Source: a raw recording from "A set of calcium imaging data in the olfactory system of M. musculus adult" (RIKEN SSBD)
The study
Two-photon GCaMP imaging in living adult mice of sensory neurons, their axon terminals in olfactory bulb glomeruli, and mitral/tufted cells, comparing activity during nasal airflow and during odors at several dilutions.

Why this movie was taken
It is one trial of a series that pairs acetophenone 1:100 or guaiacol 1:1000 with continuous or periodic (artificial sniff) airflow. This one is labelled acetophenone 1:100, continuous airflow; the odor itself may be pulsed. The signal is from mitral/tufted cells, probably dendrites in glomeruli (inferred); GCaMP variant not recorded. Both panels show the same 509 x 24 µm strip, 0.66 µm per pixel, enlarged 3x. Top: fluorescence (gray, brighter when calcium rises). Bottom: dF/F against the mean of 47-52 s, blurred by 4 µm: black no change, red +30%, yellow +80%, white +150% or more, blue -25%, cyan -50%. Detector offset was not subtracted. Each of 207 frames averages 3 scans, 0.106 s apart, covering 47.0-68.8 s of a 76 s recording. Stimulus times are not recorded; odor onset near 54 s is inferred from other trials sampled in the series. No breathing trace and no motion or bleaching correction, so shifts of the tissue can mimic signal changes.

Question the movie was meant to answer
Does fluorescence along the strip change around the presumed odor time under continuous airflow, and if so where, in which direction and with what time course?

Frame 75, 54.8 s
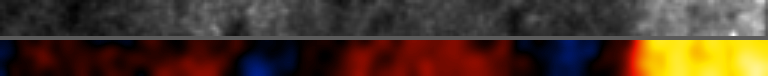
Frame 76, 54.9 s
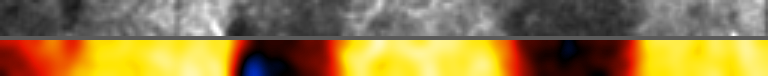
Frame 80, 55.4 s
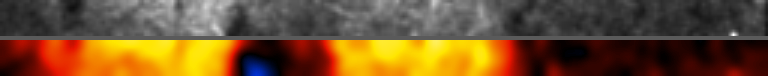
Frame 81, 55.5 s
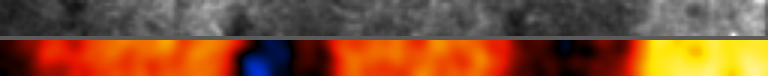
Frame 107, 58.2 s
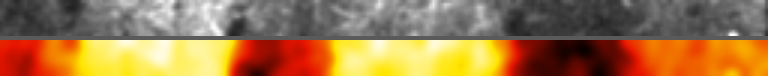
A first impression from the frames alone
One glomerulus-sized unit leads two others by a fixed delay in all ten cycles and starts to fall while they are still rising. Frames and earlier notes: the strip-end unit ignites at 54.8 s and the other two at 54.9 s. At 55.0 s the leader is already falling while the others near their peak. At 55.5 and 59.7 s it is high while they are low. Notes measure the lead at about 0.1-0.2 s in each of ten cycles about 0.6 s apart. Known: onset latency can differ between glomeruli. Inference: repeated odor pulses reach each glomerulus with its own latency, so timing could carry odor identity even under continuous airflow. The early fall could mean a briefer sensory volley, or inhibition arriving as the neighbours fire. The 0.106 s frames barely resolve the delay, and no stimulus or breathing record proves what paces the rhythm.

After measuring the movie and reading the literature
One odor-processing unit fires first every cycle
In one strip of a living mouse's olfactory bulb, one glomerulus-sized patch rose about 0.16 s before two others in all 20 cycles of two odor trials, and also lit up first at the start of two trials with a different odor; what causes its head start was not tested.

The tests that would settle the cause could not be run: no sensory-input imaging, no valve, odor or breathing trace, no unaveraged scans. What follows establishes timing in one field, not mechanism.

Glomeruli differ in how soon they answer an odor, and this strip shows it. With acetophenone under continuous airflow, three units respond in ten cycles 0.60 s apart, and the strip-end unit C rises first in 10 of 10, and in 10 of 10 again in the sister trial. The half-rise lead is about 0.165 s over A and 0.170 s over B; A and B coincide. Between frames 76 and 77 C falls while both others climb. At guaiacol onset C is also first in both continuous-airflow trials, by 0.34-0.48 s at a fixed level, making 4 of 4 continuous trials. In the periodic guaiacol trial C shows no odor response above threshold; in the periodic acetophenone trial its onset is buried in its airflow rhythm.

Could the processing have made this? Averaging three scans and the strip's height blurs time equally for all units. Injected delays are recovered within about 3 ms. The lag is uniform within units and steps between them, and B, lying between, is as late as A, which argues against scan skew or a wave. No lateral shift or repeated frame was found. Axial motion was not tested.

In clean periodic air C is nearest-ahead in 23 of 23 cycles over two trials. But a steady rhythm cannot distinguish a 0.13 s lead from a 0.47 s lag, so this supports an odor-independent head start without proving it.

Several measurements go against a simple reading. The delay is not fixed everywhere: in periodic acetophenone B's lag behind C drifts from 0.08 to 0.21 s. The strip between B and C is almost as early as C with guaiacol. C's pulses are wider than its neighbours' in continuous flow but narrower than B's in periodic flow, so a brief volley is neither shown nor generally excluded. C's trough is deeper when neighbours peak higher (r = -0.78, -0.67), which fits inhibition, though the relation weakens without cycle 1 (-0.51, -0.26) and C falls about as steeply when its neighbours are only weakly active. Inhibition may contribute to the fall; it would not explain C rising first.

Pacing is inferred. The rhythm is absent before the response under continuous airflow, favouring pulsed odor over breathing; valve pressure is not excluded.

The nearest paper opened, PMC8059884, reports latency differences between glomeruli consistent across repeated inhalations, and PMC6397951 a spread of about 150 ms. Only this instance is new. The probable source, Iwata 2017, was not found, so whether it plots this is unknown.

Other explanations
1. Inhibition of C as neighbours fire shapes the early fall. Untested and not excluded. For: C's trough is deeper when the A/B peak is larger (r = -0.78 and -0.67, n = 9 cycles each), but without cycle 1 this weakens to -0.51 and -0.26; shared adaptation could produce it. Against: C's steepest normalised fall is alike when A and B respond weakly to air (0.15-0.16) or strongly to odor (0.15-0.19). As contributor 0.35; as sole cause of the lead 0.05, since C also rises first.
2. Briefer sensory volley in C. In continuous trials C is wider (0.30-0.34 against 0.25-0.26 s), against it. In periodic trial 132 C is narrower than B before odor (0.26 against 0.34) and than A and B during odor (0.26 against 0.34), which goes the other way. Bins are coarse (0.04 s). Probability 0.1.
3. Pressure transients from odor valves drive the airflow-sensitive C. Not excluded; C shows no rhythm during guaiacol, but suppression could hide it. 0.2 as contributor.
4. Breathing paces the rhythm. Disfavoured by its absence before odor; no trace. 0.05.
5. Scan skew, travelling wave, motion. A scan lasts about 35 ms (inference), A and B coincide, the lag is a step, no lateral shift. <0.02.

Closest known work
Nearest opened: PMC8059884 (passages): glutamate input to mitral/tufted dendrites; latency differences between glomeruli seen in single trials and consistent across repeated inhalations, range 127 ms. Same kind of effect; differs in sensor and natural inhalation. What is left as new is only this instance, under nominally continuous airflow.
PMC6397951 (passages), Homma 2019: onset latencies over about 150 ms, narrow within a glomerulus; juxtaglomerular cells.
PMC6597857 (passages): input-burst latencies glomerulus- and odor-specific; output cells more diverse.
PMC12236928 (passages): latency rank of two glomeruli swaps between odors.
PMC13116878 (passages): summarises Iwata 2017 on airflow responses (about 50% of glomeruli in sensory axons, about 80% in mitral dendrites).
PMC9145232 (passages): mitral/tufted cells follow fluctuating odor pulses up to 20 Hz.
Iwata 2017: not opened.

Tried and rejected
Corrected after checking: the statement that the lead cannot be tested with guaiacol (onset shows it in 2 of 3 trials); the statement that C's lead in clean air is proven (phase is ambiguous); the statement that C's response is not brief (true only in continuous trials). Rejected: travelling wave or scan skew, lateral motion and duplicate frames. Not interpreted: phase of the B-C strip in acetophenone (r = 0.43-0.59); C's phase during guaiacol (amplitude 0.01-0.07); C's threshold time in trial 132. Could not be run: unaveraged scans, sensory input, stimulus and breathing traces.

